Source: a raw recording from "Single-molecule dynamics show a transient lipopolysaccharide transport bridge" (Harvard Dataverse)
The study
The authors image bacteria (inferred to be live Escherichia coli) with one dye-labelled subunit of the LPS transport machine (LptA, B, C, D or E). These proteins carry LPS from the inner to the outer membrane. The collection includes fast recordings for tracking, slower ones for spot lifetimes, and conditions with altered LptC or LpxC inhibition.

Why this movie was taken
It is one of several lifetime recordings of labelled LptA, the periplasmic subunit, in untreated cells; no stimulus is recorded. Grey is LptA fluorescence (tag and exact dye unknown), in a single panel without cell outlines. TIRF lights only the side of each cell next to the coverslip. The movie is the first 150 of 400 frames, 0.50 s apart (0 to 74.8 s; exposure unknown). A spot-rich 30.7 µm square was cropped from an 82 µm field, at 0.080 µm per pixel after 2x enlargement. It was lightly smoothed, with a static background subtracted and fixed contrast; the brightest objects saturate. Bleaching and drift are uncorrected. Spots are diffraction-limited and may vanish by bleaching, blinking or leaving the lit zone; some may be dye on the glass. Brightness and spot counts are not comparable between movies.

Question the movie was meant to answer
How long do individual LptA spots remain visible, and how do their position and brightness behave over time?

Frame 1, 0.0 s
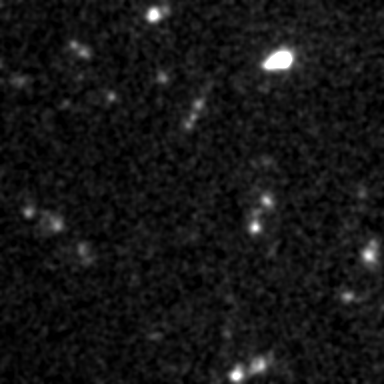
LptA is the periplasmic link in the LPS transport machine. Other work shows that LptB2FG extracts LPS from the inner membrane using ATP and passes it through LptC to LptA, whose β-jellyroll domains join end to end into a bridge to LptDE, which inserts LPS into the outer leaflet. A free LptA molecule should diffuse through the periplasm fast enough to smear during most camera exposures, whereas one docked in a bridge should stay put as a compact spot. How long spots last therefore limits how long LptA stays docked, provided bleaching and blinking can be separated from release.

At the start, some LptA is already concentrated at discrete sites, in a couple of dozen spots of unequal brightness. Several lie in pairs or short rows; one row of three spans about 2 µm, which would fit several sites along one rod-shaped cell, though no outlines confirm this. Faint haze around a few spots could be mobile or out-of-focus LptA. Brighter spots may hold several labelled molecules or unresolved neighbours. The saturated patch, over 2 µm long, is too large for a single complex and is probably a heavily labelled cell or aggregate. One frame cannot distinguish docked LptA from dye on the glass.

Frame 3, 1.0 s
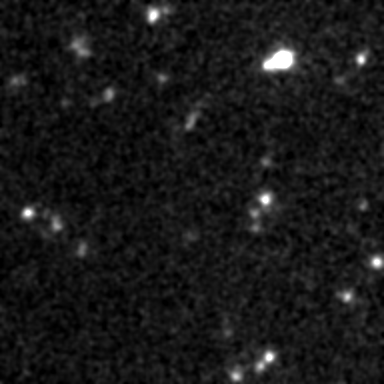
LptA behaves as a mixed population over this second: many molecules hold their sites while others exchange or move. Several compact spots stay in place through all three frames, as expected if their LptA is docked, though dye on the glass would look the same. At the upper right, where no spot was visible at first, a faint smear at 0.5 s gives way to a compact bright spot at 1.0 s. This is probably a mobile LptA being captured, although a blinking dye could also switch on.

Loss is visible too: the far member of the three-spot row is present at 0.5 s but essentially gone at 1.0 s, through release, bleaching or blinking. Near the right edge, the bright spot is replaced by one about 0.8 µm away, either a hop or a different molecule lighting up. In the central group, the lower site dims over both steps while a third site, about 1.2 µm closer to the upper one, strengthens. Some LptA may have moved between them, or one label may have been lost as another appeared.

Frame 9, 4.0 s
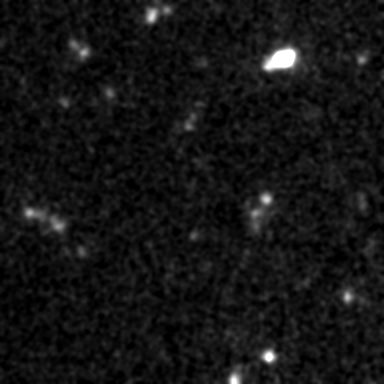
LptA occupancy keeps turning over while some sites persist, and the losses look abrupt rather than gradual. The bright spot at the right edge holds its place through 2.0 s, leaves only a faint trace there at 2.5 s and is gone by 3.0 s. Such a sudden drop fits one or a few LptA molecules undocking, or their dyes bleaching. In the lower pair, one member fades out by about 2.0 s while its neighbour, roughly 1 µm away, stays bright, so drift or focus change cannot explain the loss.

Disappearance is not always final. The spot beside that pair almost vanishes from 1.5 s, then returns brightly at 4.0 s within about 0.3 µm. Blinking would do this, but so would a fresh LptA docking at a bridge that stayed put. The upper-right spot that appeared at 1.0 s stays in place for 3 s, fluctuating and then dimming, which favours a held molecule over a passing one. The main central spot also persists.

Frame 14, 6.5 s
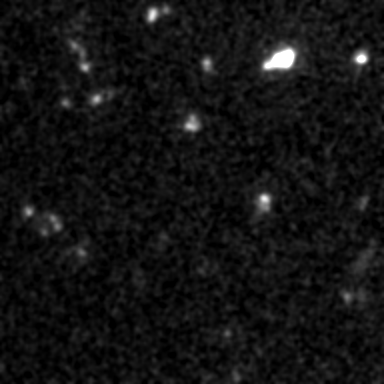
LptA shows both held and roaming behaviour, sometimes apparently within one cell. In the central group one molecule or cluster holds its site while its companion's signal sits about 1.4 µm away at 4.5 s, 2.5 µm at 5.0 s, and nearly merges with it by 6.5 s. Next to the stable lower-right site, extra spots come and go between 4.5 and 5.5 s; a diffuse streak lies along the same axis at 6.5 s. Both patterns fit periplasmic LptA diffusing along a cell and pausing briefly, though separate molecules blinking on could mimic the movement.

The upper-right site, dimming at 4.0 s, brightens from 4.5 s and stays bright through 6.5 s, so its dimming was not permanent bleaching of its only label. Extra LptA may have docked there, or a dark dye recovered. Lower down, the bright spot fades at 5.5 s and disappears by 6.0 s, when its neighbour is also nearly lost; other sites persist, ruling out field-wide defocus but not bleaching.

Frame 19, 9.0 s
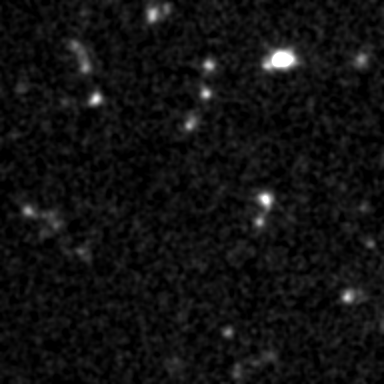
LptA repeatedly reoccupies the same places after gaps. At the lower right, the site fades into weak haze from 7.0 to 8.5 s, then a compact bright spot returns at 9.0 s within about 0.1 µm of its earlier place. In the upper middle, a spot seen at 6.5 s is lost by 7.5 s and relights at 9.0 s about 0.2 µm from where it was. A bridge that outlives its LptA occupants would explain the first return, but one blinking dye on a held molecule or on glass would do so equally well; the small offset of the second fits a new molecule or a moving one slightly better. About 2.3 µm from the relit spot, another appears faintly at 8.0 s and holds through 9.0 s, probably a new capture or a dye switching on.

Beside the steady central site, the companion signal separates again and becomes compact about 2 µm away at 9.0 s, consistent with LptA roaming and pausing.

The upper-right site, lit since 1.0 s, drops sharply between 8.5 and 9.0 s without vanishing, as if one of several labels bleached or left.

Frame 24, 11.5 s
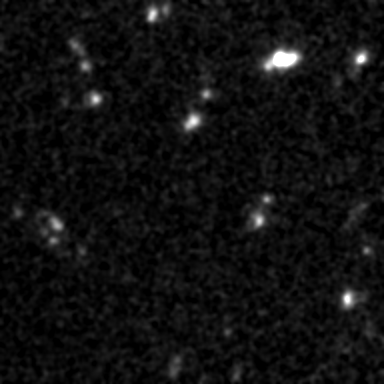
LptA occupancy is being redistributed between neighbouring sites, and the central site, steady until now, is no longer exempt. It stays bright through 10.5 s, then drops by 11.0 s and dims further, while the companion about 1.8 µm away brightens from 10.5 s. Signal links the two at 10.0-10.5 s, so LptA may have moved between them along one cell, although independent bleaching and new docking could look the same.

The upper-right site brightens again: a faint smear at 9.5 s becomes compact by 10.0 s and is bright from 10.5 s. Its earlier drop was therefore not simply irreversible loss; LptA probably docked there again, or a dark dye recovered.

In the upper middle, the end spot fades at 9.5 s and is gone by 10.0 s, whereas its neighbour persists, dimmer, and the third site brightens abruptly at 11.5 s. Such opposite changes only micrometres apart argue against focus drift and fit local turnover, but not bleaching-free release times.

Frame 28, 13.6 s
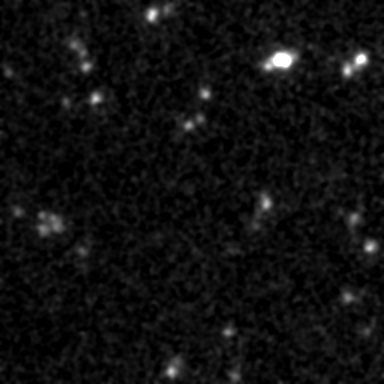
LptA keeps alternating between compact, held states and smeared, mobile ones, within single sites and along what are probably single cells. In the central pair, the signal is compact at the lower site at 11.5 s, smears across both at 12.0 s, fades, returns to the lower site at 13.1 s and sits mainly at the upper one by 13.6 s. Repeated smearing along one axis fits LptA diffusing in the periplasm and pausing, although blinking of several molecules could contribute.

The upper-middle site that lit at 11.5 s was short-lived at full brightness: it drops by 12.6 s and resolves into two dim spots about 1 µm apart by 13.6 s, so it probably held several labels that dispersed or bleached unequally. Its neighbour persists.

New occupancy appears about 1.4 µm from the upper-right site at 13.1 s and brightens, while at the bottom a smear condenses into a compact spot by 12.0 s and stays, as capture would produce. The lower-right site dims over successive frames, consistent with loss of labels in more than one step.

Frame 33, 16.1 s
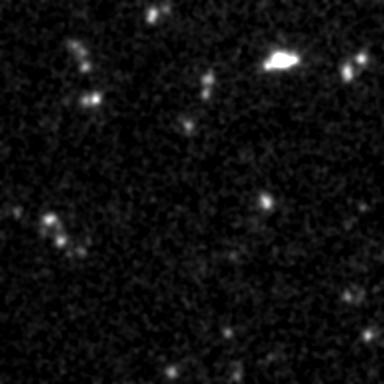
LptA in several places shifts from spread-out signal to compact, held sites, as expected when mobile molecules dock. In the left-hand group, a diffuse patch draws out into a streak at 14.1 s, leaves one bright compact site from 14.6 s, and gains a second about 1.9 µm away at 16.1 s. The central pair, which had been alternating, settles at its upper site: that signal stays through 16.1 s while the lower one fades after 13.6 s. Its elongation at 15.1-15.6 s suggests a second molecule close by, or slight movement.

The recent upper-right arrival persists and brightens by 15.1 s as the older neighbour dims, which fits either transfer or independent docking and bleaching. Near the right edge, one LptA site is lost by 14.1 s and its neighbour dims, then disappears by 15.1 s, while farther down a spot appears at 14.6 s and persists. Docking, release, bleaching and blinking still cannot be told apart for single spots.

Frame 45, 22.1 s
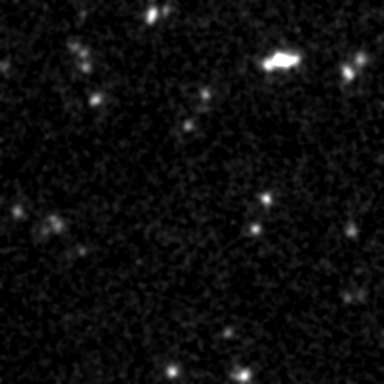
LptA spreads along what is probably one cell axis and is caught at a new site. From the central upper site, a streak extends at 18.1 s; one frame later, at 18.6 s, a compact spot sits about 2.5 µm away and holds through 22.1 s. The upper site dims and recovers but is never lost, so the newcomer is more likely an additional LptA than a simple transfer, though a dye switching on could also explain it.

At the lower right, LptA briefly loosens and re-forms before it goes: a compact spot becomes a broad smear at 17.1 s, is compact again but dimmer at nearly the same place at 17.6 s, and has faded by 18.1 s, with a smear reappearing about 0.8 µm away at 19.1 s. Bleaching alone would dim a held molecule without spreading it, so undocking and short-range diffusion probably contribute, although a second mobile molecule passing over the site could spread the signal too. In the left-hand group, both bright sites drop sharply between 17.1 and 18.1 s, making the site held since 14.6 s short-lived.

Near the right edge, LptA appears at 17.1, 19.1 and 22.1 s at positions about 1 µm apart, suggesting roaming or separate molecules. Meanwhile, one bottom site persists and its neighbour turns bright at 22.1 s.

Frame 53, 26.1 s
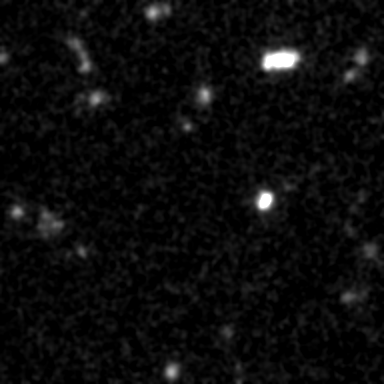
LptA becomes concentrated at one site of the central pair. Both spots dim at 22.6 s and the lower is gone by 23.6 s; at 24.1 s the upper turns far brighter, elongated toward the lost site about 2.6 µm away, and it stays bright through 26.1 s. One LptA moving up from the lower site could contribute, but the signal now appears to exceed the earlier pair combined, so probably several labelled molecules gathered there, or dark dyes recovered.

Elsewhere occupancy is brief. The bright bottom site of 22.1 s smears by 22.6 s and nearly vanishes by 23.6 s, more like undocking and diffusion than bleaching alone, while its neighbour persists. Near the right edge, LptA is compact and bright at 25.6 s but dim and spread at 26.1 s. The brighter upper-right site drops by 22.6 s and stays dimmer.

Many separate spots broaden together at 26.1 s, so a slight focus shift may mimic mobility in that frame.

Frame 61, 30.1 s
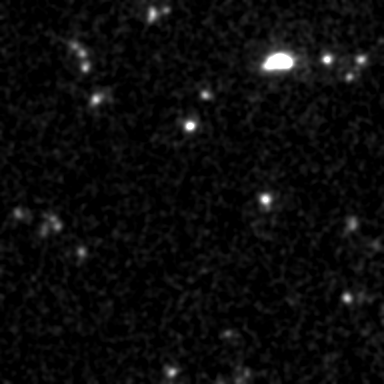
LptA gathers and disperses at different sites over these 4 s. The central cluster shrinks: it stays very bright to 28.6 s, then drops clearly by 29.6 s and loses its elongated shape, as if some of several labels bleached or left while others stayed. In the upper middle, a dim site turns bright and compact by 27.6 s and holds to 30.1 s. At 26.6 s, LptA at the neighbouring site, about 2.8 µm away, was drawn out toward it, and at 27.1 s a weak spot lay between the two, so capture of a mobile molecule is plausible, but a dye switching on there is not excluded.

Another LptA spot appears at 27.1 s between the saturated patch and the upper-right pair and is still there at 30.1 s. Near the right edge, the signal blurred at 26.1 and 26.6 s is compact again at 27.1 and 27.6 s, within about 0.5 µm, then drops to a faint trace by 28.1 s. If focus did the blurring, this was one visit rather than a new, brief one.

Many spots sharpen together by 27.6 s and broaden together again at 29.1 s, which supports the focus explanation for 26.1 s. The saturated patch changes shape, so it is probably not a rigid, fixed aggregate.

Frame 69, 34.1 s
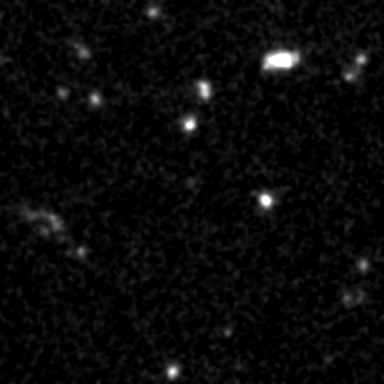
LptA at the central site loses signal and then regains it almost in place. The spot dims from 31.1 s, stays weaker to 32.6 s and is bright again by 34.1 s, while the brighter upper-middle site stays strong at 32.1 s. Defocus alone is therefore unlikely. The spot lies about 0.3 µm lower at 32.6-33.1 s before returning, so a second LptA close by, rather than one dye blinking in place, may take part in the recovery. The upper-middle neighbour also dims, brightens at 33.6 s, then splits into two lobes about 0.7 µm apart at 34.1 s, probably because a second LptA arrived.

In the left-hand group, compact spots give way to a diffuse arc nearly 4 µm long by 32.1 s, suggesting LptA undocking and spreading along one or more cells.

The spot between the saturated patch and the upper-right pair fades at 30.6 s and is gone by 31.1 s, after about 4 s in one place. Near the right edge, a new LptA spot appears at 31.1 s and holds, dimming, as its lower neighbour fades into two faint patches.

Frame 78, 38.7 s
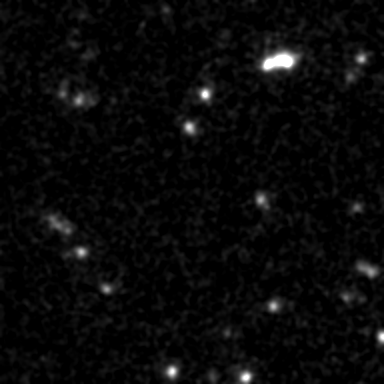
LptA is lost from several long-occupied sites at the upper left within about two seconds, while docking continues elsewhere. One member of the upper-left pair, held in every frame since 6.5 s, is almost gone at 34.6 s; by 35.6 s compact LptA sits about 1.3 µm nearer its neighbour, and it stays there through 38.7 s. Release, brief diffusion and recapture would explain this, although loss of one molecule and docking of another would look the same. Just above, the row whose upper members were lit from the start has faded by 35.6 s. Other members of this area dim in the same frame, at 35.1 s, and one recovers, so a small local movement of those cells may add to bleaching or release; the bottom site stays bright, so the whole field did not defocus.

The second lobe at the upper-middle site is gone by 35.1 s, so that probable arrival was brief. The lobe that remains stays bright while the neighbouring site dims, then recovers by 37.1 s. The central site fades unevenly and sometimes elongates, consistent with loss of labels or small-scale LptA motion.

In the left-hand group, the diffuse arc shortens and compact LptA spots stand out along its extension by 38.2 s, probably new captures. At the bottom, a site lights by 37.1 s and holds beside the persistent one. Near the right edge, a bright spot at 36.1 s has largely faded by 37.1 s.

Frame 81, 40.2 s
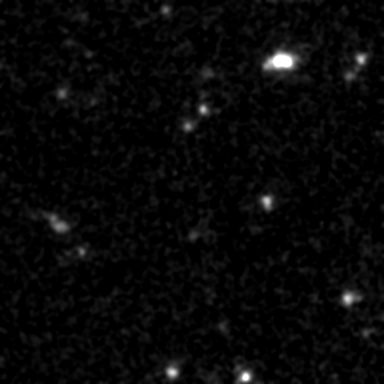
Several LptA molecules leave their sites within a frame or two while others are held, and the losses differ in kind. At the lower right, a spot seen only at 38.7 and 39.2 s is reduced to a faint trace by 39.7 s without clear spreading, which fits a brief capture, bleaching, blinking or rapid escape. Toward the right edge, an elongated LptA signal instead becomes diffuse at 39.7 s before vanishing, more suggestive of undocking. The site about 2.8 µm from it brightens over several frames through 40.2 s, so it may have captured LptA, although dye recovery would look similar.

In the upper middle, the spot blurs at 39.2 s and spreads along the pair's axis; from 39.7 s compact LptA sits about 1.2 µm nearer its neighbour, consistent with release and recapture. The central site smears, then recompacts about 0.5 µm away, as local movement or exchange would produce.

In the upper-left pair, the site occupied since 35.6 s is lost by 39.2 s. Both bottom sites persist, so whole-field defocus cannot explain these losses.

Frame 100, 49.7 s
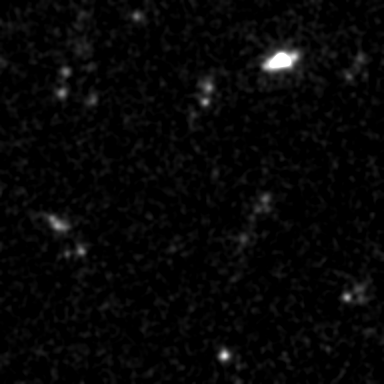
LptA that has been held for tens of seconds is lost at several sites, while other places are refilled. The upper-right site, lit in nearly every frame since 1.0 s, falls in one step between 43.2 and 43.7 s and stays faint. The lower upper-middle site, lit without a gap for over 30 s, is lost at 46.2 s as its neighbour persists. Such abrupt ends fit one or a few dyes bleaching or one LptA leaving. The left bottom site, steady since about 12 s, goes dark at 41.7 s, returns at 42.2 s within about 0.05 µm and similarly bright by 42.7 s, then goes dark again from 44.2 s. A blinking dye on held LptA, or on glass, explains that better than a new molecule. The right bottom site is also dark at 41.7 s, returns at 43.7 s, and is lost by 49.2 s, with LptA appearing about 2 µm away through a hop or a new docking.

The central site smears at 41.7 s, is nearly dark at 43.2 s, relights in place at 45.2 s and, after another dim smear, at 48.2 s. By 49.7 s weak signal trails about 3.5 µm along one line, as LptA roaming a cell would leave it, though several dim molecules could also do so.

Farther down on the right, one site is occupied throughout; from 44.2 to 45.7 s its signal brightens and lies about 0.7 µm away, then returns, probably a second LptA beside the first. Above it, LptA is compact at 45.2 s, diffuse at 46.7 s and gone by 49.7 s, more like undocking than bleaching alone.

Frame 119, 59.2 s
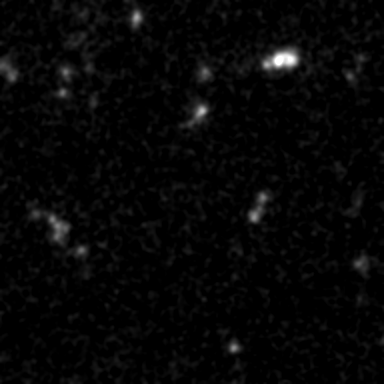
The saturated patch now looks more like one cell carrying several LptA sites than a single aggregate. Its signal falls to its lowest at 56.7 s, and at 57.7 s a core with dimmer lobes is visible; at 59.2 s it has partly recovered as three foci about 1 µm apart along 3 µm. Several labels probably bleached or moved, and others then docked or recovered.

In the upper middle, both compact spots are lost by 51.2 s. LptA then sits at a lower site from 51.7 to 54.2 s, with a brief bright spot about 5 µm above it at 53.2 s, spreads into dim haze, and is compact again by 59.2 s, about 1.8 µm from the lower site with a tail. This fits release, diffusion and recapture, though several molecules could take turns. The central signal gathers into one bright spot at 55.2 s, then settles into two spots 1.7 µm apart.

At the lower right, the frequently occupied site is lost by 51.2 s; a faint streak above it at 57.7 s gives way to a more compact signal by 59.2 s, as capture would. The current upper-left pair, stacked one above the other, and one left-hand site remain occupied throughout, so turnover is local, but rapid exchange within those sites would go unnoticed.

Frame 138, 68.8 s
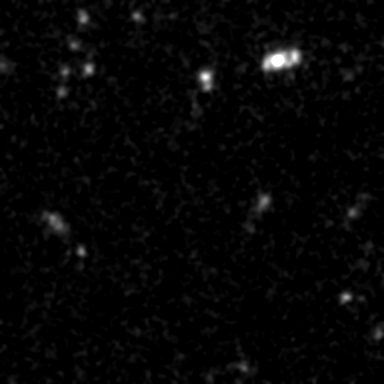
LptA refills places at the upper left that had emptied, as well as some that had been dark. Spots appear by 62.2, 64.3 and 65.8 s and remain beside the still-occupied pair, strung over about 6 µm, so probably more than one cell. The first sits within about 0.1 µm, and the last within about 0.25 µm, of members of the row that had faded by 35.6 s; the middle one had no earlier lasting spot. Such return after nearly half a minute fits a docking site or complex that outlasts its LptA, although a dye long dark could also recover. Nearby, the top site stays lit while a spot 2.6 µm away brightens from 59.7 s and is gone by 64.3 s, a short visit.

In the upper middle, LptA brightens at the upper site and gains a lobe 0.9 µm away by 64.3 s; both persist. The lower site vanishes by 65.3 s, relights about 0.5 µm away at 67.3 s and fades again, more likely another molecule than a blink. The central pair is brightest around 60-62 s, loses most of its signal by 64.3 s, and partly recovers by 68.8 s.

At the lower right, one compact site is lit in every frame from 59.7 to 68.3 s at nearly constant brightness and is lost in one step by 68.8 s, a visible dwell of about 9 s. A spot below shifts in steps just under 1 µm, suggesting LptA pausing between moves. The saturated patch repeatedly redistributes brightness among its foci, supporting several sites in one cell.

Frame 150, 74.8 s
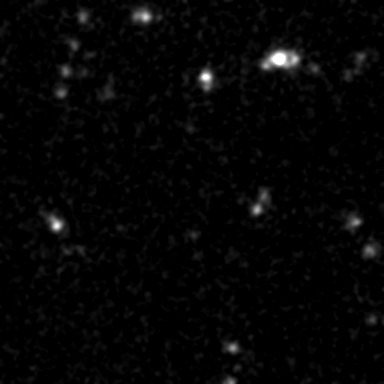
LptA in the central pair runs through a cycle of spreading and holding: its dim signal draws into a streak by 70.8 s, condenses at the upper site by 71.3 s, stays bright to 73.8 s, is dim at both sites at 74.3 s, then at 74.8 s is mainly a spot 1.1 µm lower, with weak signal left above. Capture, a dwell of about 3 s and release would explain this, though exchange between molecules remains possible.

Near the upper-left pair, one site is largely lost by 70.8 s. A brief spot at 72.8 s is missing at 73.3 s; bright LptA then sits about 0.8 µm away at 73.8 and 74.3 s and smears at 74.8 s while its neighbours stay compact, suggesting short captures and undocking, by one molecule or two. The top site gains a lasting lobe about 0.8 µm away. The left-hand signal condenses as its neighbour, lit in nearly every frame since the start, fades by 72.8 s, so one dwell or succession of occupants spanned about 72 s.

The upper-middle site dims at 72.8 s and recovers in place within a second while the central spot stays bright, so blinking or rapid exchange is likelier than defocus. Sites thus outlast many visits lasting seconds, but bleaching and blinking keep these from being true docking times.

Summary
LptA is the periplasmic link that, in other work, bridges LptB2FG–LptC to LptDE through stacked β-jellyroll domains so that LPS can cross to the outer membrane (PMC5575297). Here labelled LptA was in at least two states: compact spots that kept their place, probably docked, and smears or streaks that were probably diffusing molecules. The two states interchanged throughout. A smear became a spot at the upper right by 1.0 s, and a streak from the central site at 18.1 s was followed by a new spot at 18.6 s. At the lower right, a spot smeared at 17.1 s, re-formed at 17.6 s and faded by 18.1 s. The central site was dark at 43.2 s and relit at 45.2 s, having been very bright from 24.1 to 28.6 s. By 74.8 s some early sites were empty. Others had refilled, including two in the upper-left row, which was lit at first and had faded by 35.6 s, and some were newly lit. The diffuse background fell steadily to about a quarter, and fell in the other recordings examined too, so this is probably bleaching. A few frames, near 26.1 and 29.1 s, were slightly out of focus.

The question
The movie answers this partly. Followed frame to frame without bridging gaps, the brighter spots stayed visible for about 1 s at the median; about 17% lasted at least 5 s, 8% at least 10 s and 3% at least 20 s. These figures depend on the detection limit, and another untreated LptA recording gave similar ones. One lower-right spot lasted about 9 s; the final central dwell lasted about 3 s. Some positions were occupied far longer: the upper-right site from 1.0 to 43.2 s, a bottom site from about 12 to 41 s, and one left-hand site for about 72 s. Different molecules may have taken turns there, and dye on glass is not excluded. An isolated held spot stayed within about 0.05 µm, so drift was negligible over those 30 s, whereas apparent relocations spanned about 0.3-3 µm. Brightness often fell abruptly or in steps and sometimes recovered. Bleaching, blinking and unresolved labels remain uncorrected, so these are visible durations, not docking times.

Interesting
1. LptA returns to the same positions after gaps (9.0 s, 45.2 s, and one upper-left site after nearly half a minute). About half of the lost spots were followed within 10 s by one within about 0.25 µm, far more than restarts spread over the surrounding 1-2 µm would give, though dim spots flickering at the detection limit inflate this. Bridge partners may stay assembled while LptA exchanges. Labelled LptB and LptC also return in place, so this is not special to LptA, and the bottom site's half-second gap at 41.7 s, with return to the same spot and brightness, looks like blinking. I am confident of the recurrence but unsure of its cause. Two-colour imaging with LptD or LptC, plus blinking controls on fixed cells, would test this.

2. The central site became much brighter at 24.1 s as its neighbour vanished, then dropped by 29.6 s. Several LptA molecules may have gathered, perhaps in adjacent bridges or a cluster. The brightening exceeded the earlier pair combined, but the number of molecules is a guess. Calibrated single-dye step counting and super-resolution imaging would test it.

3. The saturated patch, about 3 µm long, resolved into foci about 1 µm apart once it dimmed after 56.7 s, and still showed several at 74.8 s. One cell may carry several LptA sites and far more label than its neighbours, through higher expression, uneven labelling or poor health. I have low to moderate confidence. Cell outlines, a viability dye and a second, total-protein label for LptA would separate these.

